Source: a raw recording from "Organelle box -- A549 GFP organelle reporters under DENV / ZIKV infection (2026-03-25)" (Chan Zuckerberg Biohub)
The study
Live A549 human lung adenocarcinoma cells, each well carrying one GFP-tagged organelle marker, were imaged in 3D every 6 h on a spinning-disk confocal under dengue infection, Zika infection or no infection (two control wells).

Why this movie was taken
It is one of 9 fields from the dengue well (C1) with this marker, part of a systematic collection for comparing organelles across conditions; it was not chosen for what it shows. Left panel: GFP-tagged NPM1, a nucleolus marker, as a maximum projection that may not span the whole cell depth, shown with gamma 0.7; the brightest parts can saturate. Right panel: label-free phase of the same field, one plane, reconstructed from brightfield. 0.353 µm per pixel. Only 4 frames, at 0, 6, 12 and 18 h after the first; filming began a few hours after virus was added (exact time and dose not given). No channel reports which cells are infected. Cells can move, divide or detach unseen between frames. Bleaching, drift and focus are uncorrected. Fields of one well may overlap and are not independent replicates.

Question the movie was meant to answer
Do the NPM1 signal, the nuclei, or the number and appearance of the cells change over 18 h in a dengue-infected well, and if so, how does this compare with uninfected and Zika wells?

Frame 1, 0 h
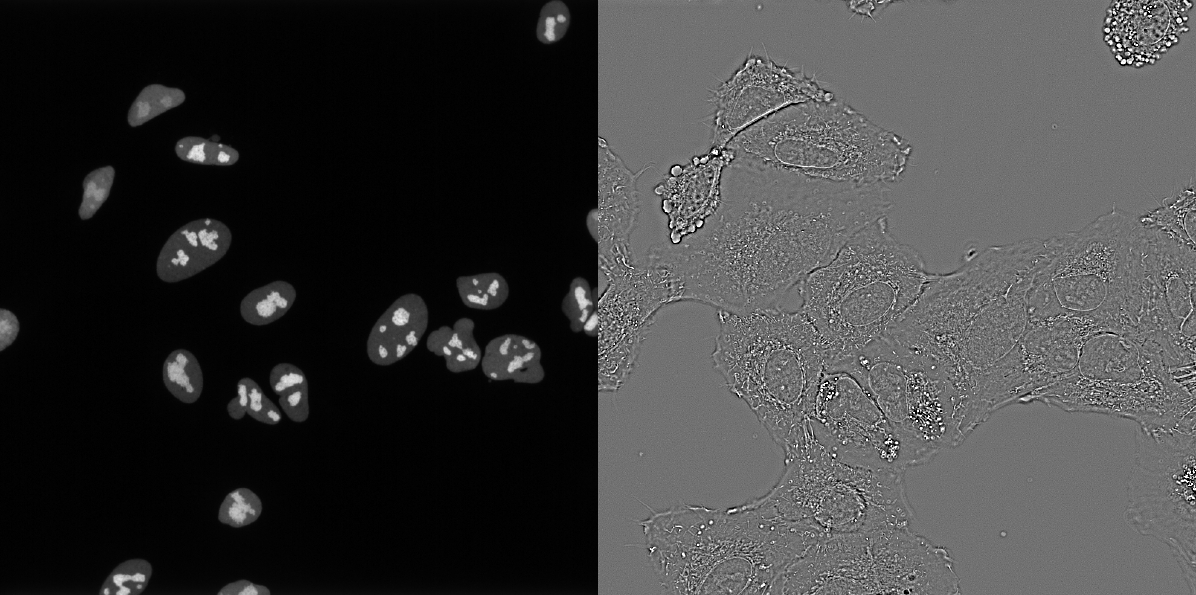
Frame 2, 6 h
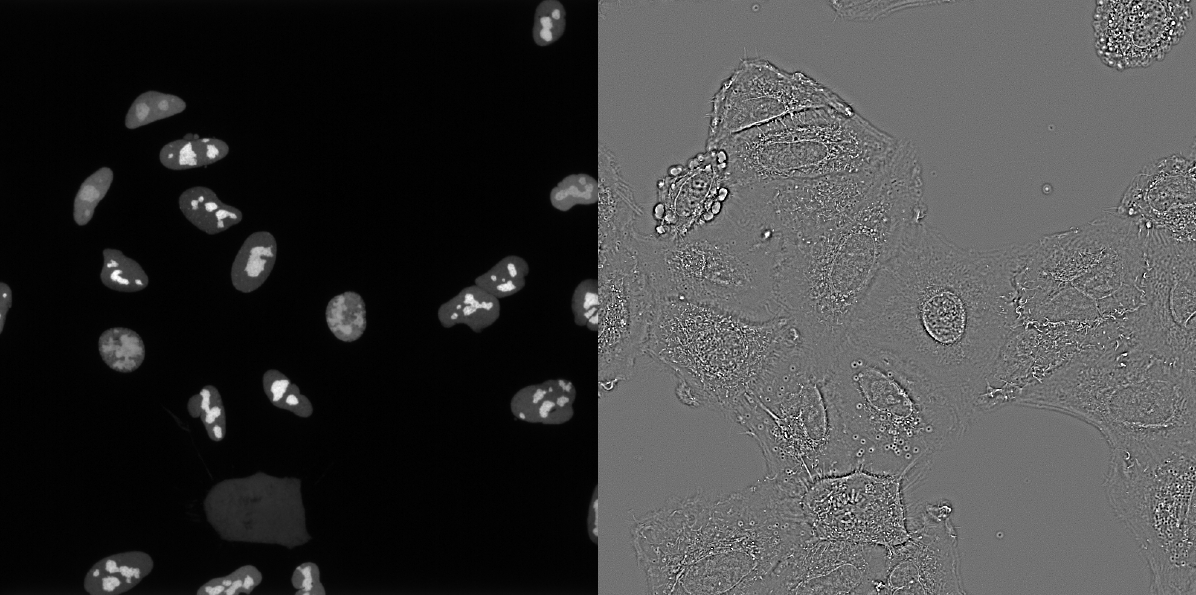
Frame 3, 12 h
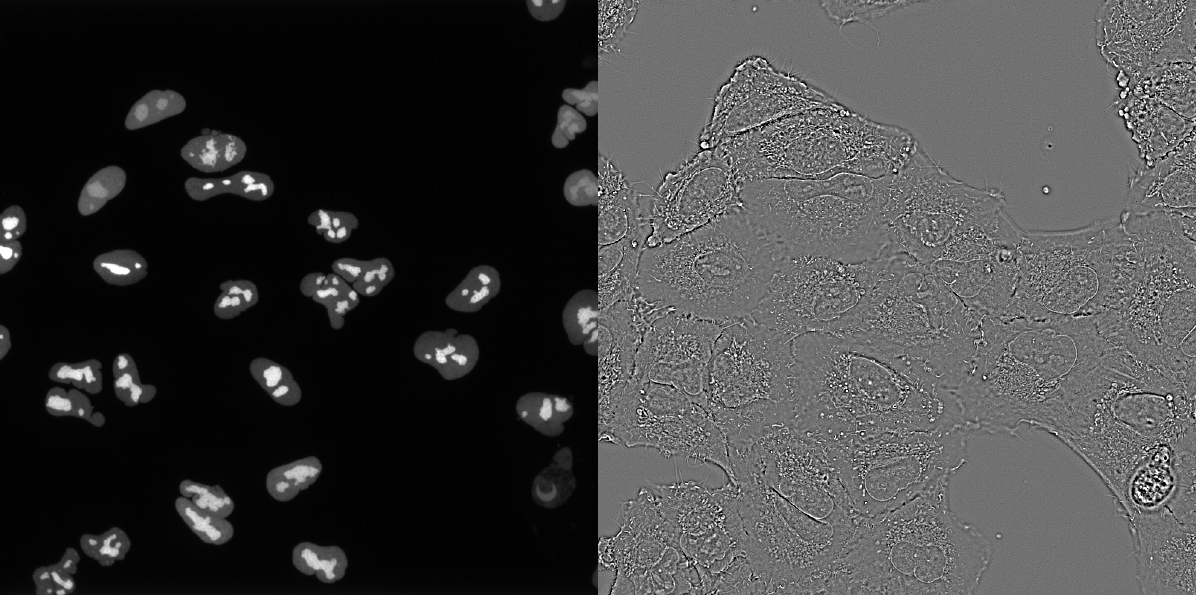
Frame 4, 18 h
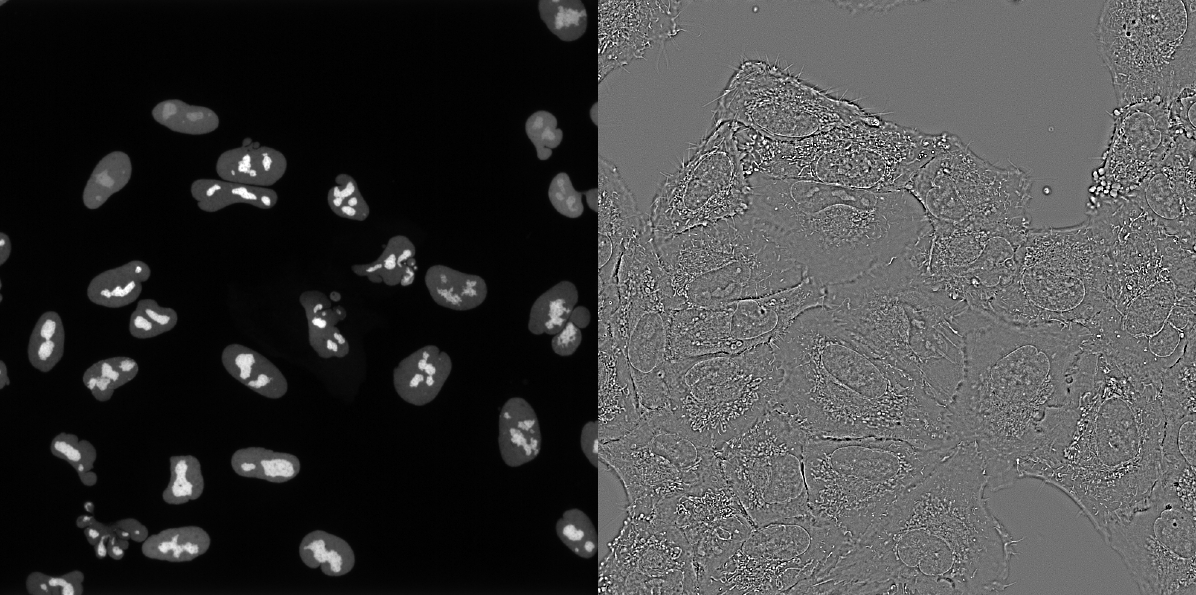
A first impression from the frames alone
Both sisters of one division fragment hours later, perhaps because a chromatin bridge joins them. Frames: one rounded, probably prophase nucleus at 6 h is replaced by two touching, lobed nuclei at 12 h, one with a blunt tail. At 18 h they have moved apart, both carry small fragments on one side, and the upper one has a pointed extension roughly toward its sister. Knowledge: chromatin bridges can persist into interphase, deform both nuclei as the cells separate, and promote envelope rupture and micronuclei. Inference: the same delayed defect in both sisters points to a shared mitotic error, with separation doing the later damage, rather than two independent interphase events. No bridge is seen, because NPM1 would barely mark one.

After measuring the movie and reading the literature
A likely sister pair of nuclei fragments
Two touching cancer-cell nuclei, probably sisters from one division, were lobed at 12 h and had small pieces on one side by 18 h, when one cell clearly and the other faintly showed nuclear protein in the cytoplasm; no bridge between them is seen, and damaged neighbouring nuclei also occur without infection.

Two tests that this claim needs cannot be run here: following the cells between 6 and 12 h, and a DNA or envelope marker. The cause is therefore untested, and this is one pair.

What is seen: at 6 h a rounded nucleus with meshed NPM1 signal, probably in prophase, sits in a large flat cell. At 12 h two touching, lobed nuclei lie there, one with a blunt tail. At 18 h they have separated and both have small pieces on one side. Sisterhood is inferred from position and size; a second matched pair nearby could have been swapped with it. The apparent delay in fragmentation could also come from the projection hiding pieces at 12 h.

The pixels add cytoplasmic GFP. At 12 h it is 0.6% of nucleoplasm around the pair, like four neighbours (0.47-0.79%). At 18 h it is 5.0% in the lower cell and 1.8% around the upper, against 0.14-1.03% at six comparison nuclei; these are the only 2 of 21 scored objects above 0.9%. The lower cell's leak is clear. The upper is weak and may include signal from its neighbour. Some presumed freshly divided cells also carry cytoplasmic GFP, but this pair lacked it at 12 h. Envelope opening is the simplest inference.

No bridge is seen. One injected straight line was detected at 1% of nucleoplasm and missed at 0.5%; the real gap holds nothing stronger than noise and haze. A nucleoplasmic neck elsewhere in the frame is plain. A bare, curved, out-of-plane or broken thread could escape. Daughters joined by bridges are known to be deformed by tension, so I leave this near 20%.

The better-supported account is misshapen daughters whose envelopes later failed. Lobed or fragmented neighbouring pairs occur in 3 of 5 other movies, two of them uninfected, and low-solidity nuclei overlap with controls. But the full pattern repeats in 0 of 5, and in 1 of 4 presumed pairs here. A fragmented nucleus in the same frame shows no leakage (0.18%), so the two are separable. One Zika pair loses its cytoplasmic haze by 18 h, consistent with repair, though recent mitosis could explain its start. Spontaneous, mostly repaired rupture in misshapen cancer nuclei is known. Nothing supports a dengue effect.

No paper accompanies the record. What remains new is whether sisters share the timing of delayed damage. Imaging H2B, BAF and an NLS reporter every few minutes from mitosis in control wells, comparing sisters with unrelated neighbours, would test it.

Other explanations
1. Chromatin bridge pulling on both nuclei (first reader): about 20%. For: pointed upper nucleus, paired damage, separation in the same interval. Against: no thread seen at 18 h. Best real line contrast was 0.49; one injected straight line at one position was picked out at 1% of nucleoplasm (0.82) and missed at 0.5%. Only that geometry was tested and areas near nuclei were masked. A nucleoplasmic neck at (583,198) in the same frame is plain (grey about 30-40). A GFP-poor, curved, out-of-plane or broken thread remains possible. Pieces lie to one side, not along the pair axis.
2. Pieces already separate at mitotic exit, hidden over or under the nuclei in the 12 h projection: about 15% as sole account.
3. Early cell death: about 5%. Both cells look flat without blebbing at 18 h; nothing is filmed later.
4. Dengue effect: about 5%. Infection of these cells is unknown, and damaged pairs occur in uninfected wells.
5. Focus, projection or display artefact: about 5%.
Separate question: the two are not sisters, 20-25%; then shared damage is coincidence or a local cause such as crowding.

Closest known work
Nearest opened for the proposed cause: PMC12528419 (opened, passages): daughters joined by chromatin bridges are under tension and deformed; strong deformation needs an intact bridge. Same: paired distorted daughters. Differs: bridges visualised; none seen here.
Nearest opened for the leakage: PMC7529418 (opened, passages): review citing Vargas et al. 2012, spontaneous rupture with NLS-GFP escape in about 8% of osteosarcoma cells, mostly repaired, in lines with misshapen nuclei. Same: nuclear GFP escaping. Differs: no sister analysis in the passages read.
PMC13258145 (opened, passages): mitotic defects give lobulation, micronuclei and persistent bridges. Differs: drug or BAF loss.
PMC2851613 (abstract): HeLa time-lapse; micronuclei after mitosis from lagging chromatids or bridges, buds from bridges or in interphase; replication stress.
PMC7347108 (abstract): actomyosin forces needed for initial bridge breakage.
PMC8657813 (abstract): interphase rupture by cytoskeletal compression.
PMC12669966 (abstract): blebs and NLS-GFP rupture tracking.
PMC5180086 (abstract): mitosis abnormalities in Zika-infected neural progenitors.
PMC4644232 was opened by mistake and is unrelated.
Left as new: only the possible shared timing of delayed damage in two sisters, in one pair.

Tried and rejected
Connection threshold between the nuclei: uninformative, they join only at haze level. Line search with an injected line: no line above the noise and haze level, sensitivity shown for one geometry only. Leftover mitotic GFP: rejected, 12 h was at baseline. Dengue specificity: not claimed, control lobing overlaps (touching nuclei merge, small n). Other parents for the 12 h pair: the 6 h touching pair near (470,308) and (503,277) is closer to (475,289) and (447,353), but this is not proved. Searches for correlated rupture in sisters found no direct report, which is weak evidence.
Projection: the maximum projection can hide pieces above or below a nucleus at 12 h, can make overlapping separate objects look attached, and may miss depth; it could therefore create the apparent delay. It cannot easily create the lower cell's whole-cell haze, as other cells in the same frame stay dark. Reduced size, gamma and 8-bit levels limit faint threads and the upper cell's value.

